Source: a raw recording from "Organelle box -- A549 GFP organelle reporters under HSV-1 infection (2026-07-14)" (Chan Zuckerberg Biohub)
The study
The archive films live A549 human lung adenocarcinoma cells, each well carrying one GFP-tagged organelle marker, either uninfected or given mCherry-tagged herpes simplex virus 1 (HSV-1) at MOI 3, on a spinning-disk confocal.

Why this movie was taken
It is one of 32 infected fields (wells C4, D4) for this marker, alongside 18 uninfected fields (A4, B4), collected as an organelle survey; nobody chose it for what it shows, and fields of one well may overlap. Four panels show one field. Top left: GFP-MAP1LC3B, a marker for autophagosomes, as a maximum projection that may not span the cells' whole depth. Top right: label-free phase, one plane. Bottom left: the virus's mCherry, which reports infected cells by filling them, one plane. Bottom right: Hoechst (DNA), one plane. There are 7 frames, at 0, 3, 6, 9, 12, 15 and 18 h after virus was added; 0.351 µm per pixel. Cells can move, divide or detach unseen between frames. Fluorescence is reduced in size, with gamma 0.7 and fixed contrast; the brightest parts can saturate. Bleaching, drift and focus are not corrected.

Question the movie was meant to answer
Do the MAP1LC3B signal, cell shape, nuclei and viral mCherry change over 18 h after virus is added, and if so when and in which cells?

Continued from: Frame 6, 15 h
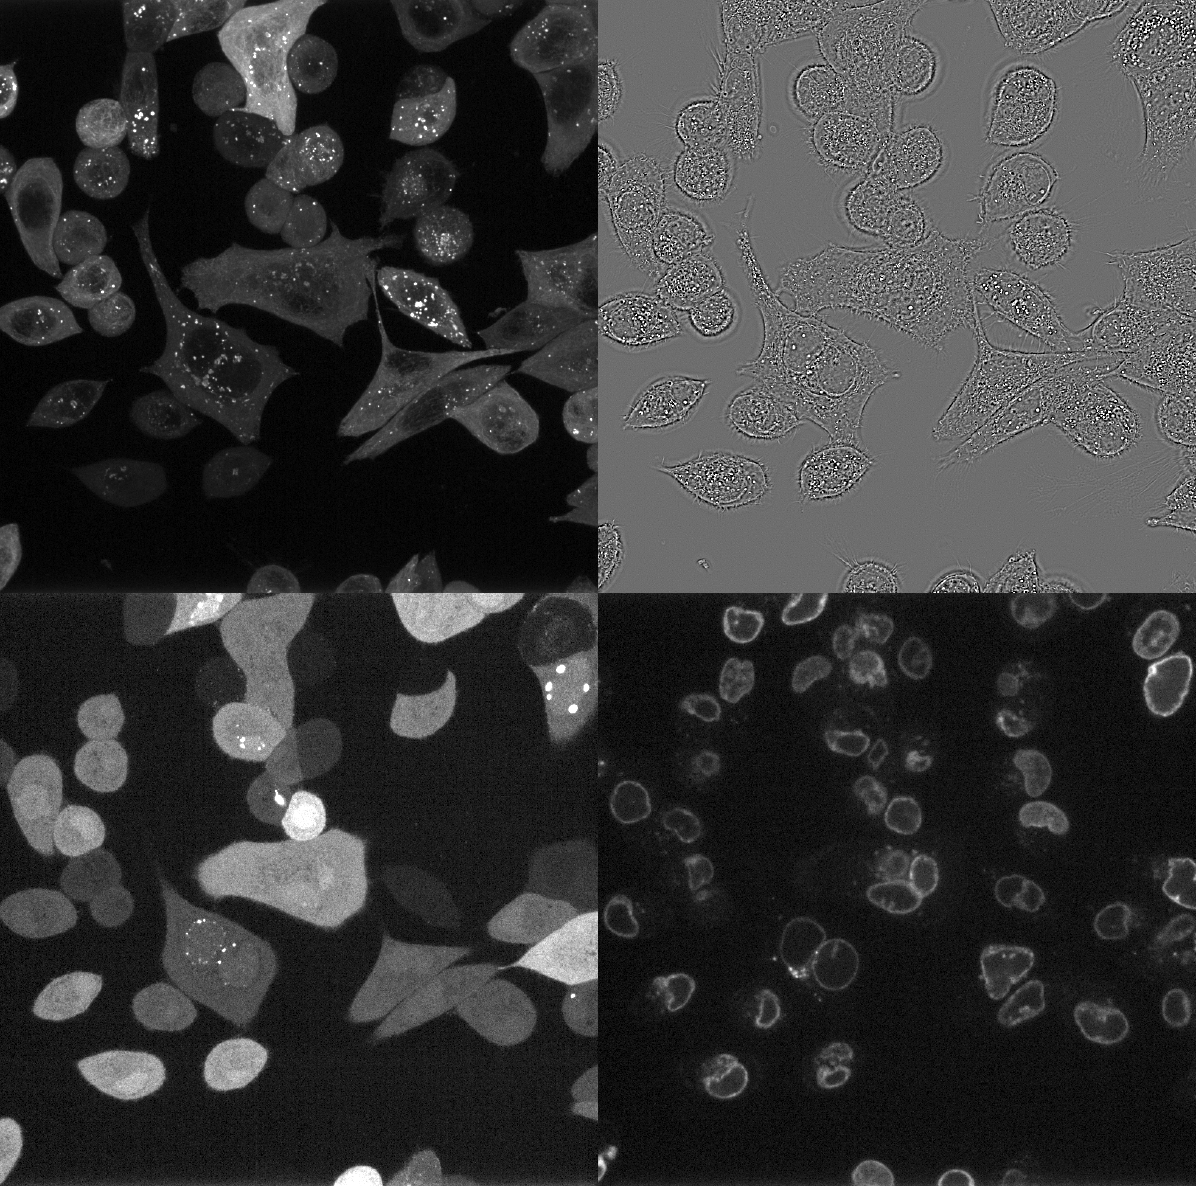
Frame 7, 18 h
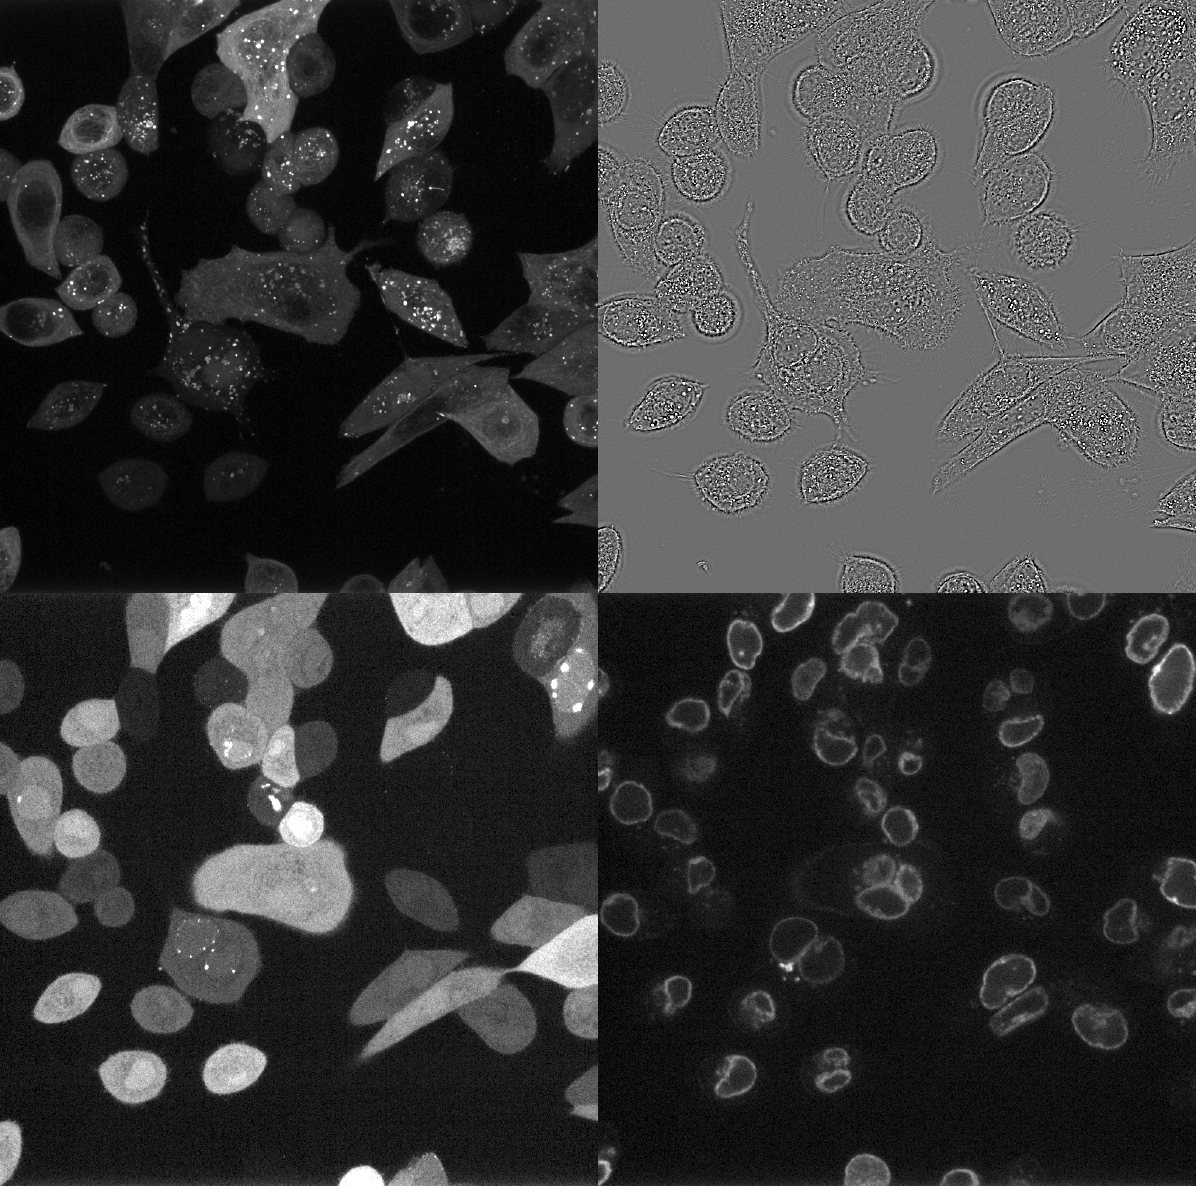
HSV-1 gene expression keeps advancing in late-starting cells. mCherry becomes clear in the lower-island spindle and strong in a small central-cluster cell, and also rises steeply in the rounded cell beside the tall upper cell. The triangular cell's elongated neighbour brightens faster than the triangular cell. A narrow bridge, already touching at 15 h, joins it to the very bright cell at the right edge, so some reporter may be passing across. A clear step in mCherry still separates the two, however, unlike the even filling of the merged cells, so full fusion is not shown and its own viral expression or overlap could explain the rise.

LC3B puncta become more prominent in several strongly mCherry-positive cells, including the tall upper cell, the one now spindle-shaped at upper right and, modestly, the broad merged cell. This weakens the 12 h suggestion of lasting viral restraint; more formation or poorer clearance fits, but puncta alone cannot separate them.

The left merged cell contracts, leaving a beaded, LC3B-positive tail and retraction fibres. The triangular cell's nucleus becomes a smooth oval rim, consistent with enlarging replication compartments. Most infected cells remain attached, without widespread lysis.

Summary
HSV-1 takes over these cells unevenly: its genes are expressed in the nucleus, chromatin is displaced, adhesion loosens, and LC3B membranes reorganise. At 0 h no cell shows mCherry, and at 3 h one newly rounded cell carries a trace; LC3B is mostly diffuse with scattered basal puncta. By 6 h about six cells clearly express the reporter, while rounding and retraction already extend to mCherry-negative cells. By 9 h over twenty cells are positive, and two groups of neighbours appear to have fused into cells with three and two nuclei, both puncta-rich; by 12 h a third, tall merged cell appears. From 9 to 18 h mCherry brightens and late starters join. Infected nuclei increasingly become thin Hoechst rims around dark interiors, as expected if viral replication compartments push chromatin outward. LC3B diverges between cells: puncta fall in the broad merged cell at 12 h, stay dense in several cells with little or no mCherry, and rise in several strongly positive cells by 18 h. Some rounded cells re-spread, and most infected cells remain attached at 18 h.

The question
Mostly answered. mCherry clearly changes: absent at 0 h, a trace in one cell at 3 h, clear at 6 h, in about half the cells by 9 h and still rising at 18 h. A few infected nuclei rim from 6 h; rims reach about half of measurable nuclei at 12 h and 60 to 75% at 15 and 18 h, against at most 15% in two uninfected fields. Two rounded upper-right cells without clear mCherry keep more filled nuclei at 15 and 18 h. Cell shape changes by 3 h and strongly by 6 h: cell cover falls from 66 to 40% over 18 h here, and falls in two other infected fields, while the uninfected fields spread and fill. Rounding therefore goes with virus exposure, though it also affects cells without reporter. LC3B puncta per cell area rise from 9 h in this field and at 9 h in both other infected fields, while they stay low in the uninfected ones; retraction contributes, and single cells differ in direction. Puncta alone cannot distinguish autophagosome formation from poor clearance.

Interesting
1. LC3B puncta increase as neighbours apparently fuse. The first two merged cells are puncta-rich at 9 h, and the broad one then loses about a third; the tall one gains them only after merging. Fusion could trigger membrane damage and autophagy, or merely pool contents. Fusion is fairly likely, the link weak. Faster imaging with a membrane dye, a fusion-defective glycoprotein B mutant and bafilomycin would test it.

2. Compact mCherry bodies form in a minority of infected cells. The upper-right edge cell has granules at 9 h and large globules from 12 h; the left merged cell has smaller ones. The large globules show no matching LC3B signal, and the smaller ones overlap LC3B at most partly at 12 h, so they are probably not autophagosomes. Lysosomal accumulation of acid-resistant mCherry, or aggregation, could explain them. Their presence is clear, their identity unknown; LAMP1 staining and lysosome inhibitors would help.

3. Two rounded upper-right cells with many LC3B puncta show no clear mCherry at 18 h despite positive neighbours. They could be stressed bystanders, or carry stalled or early infection; confidence is low. Staining for ICP4 and interferon-response proteins would separate these.

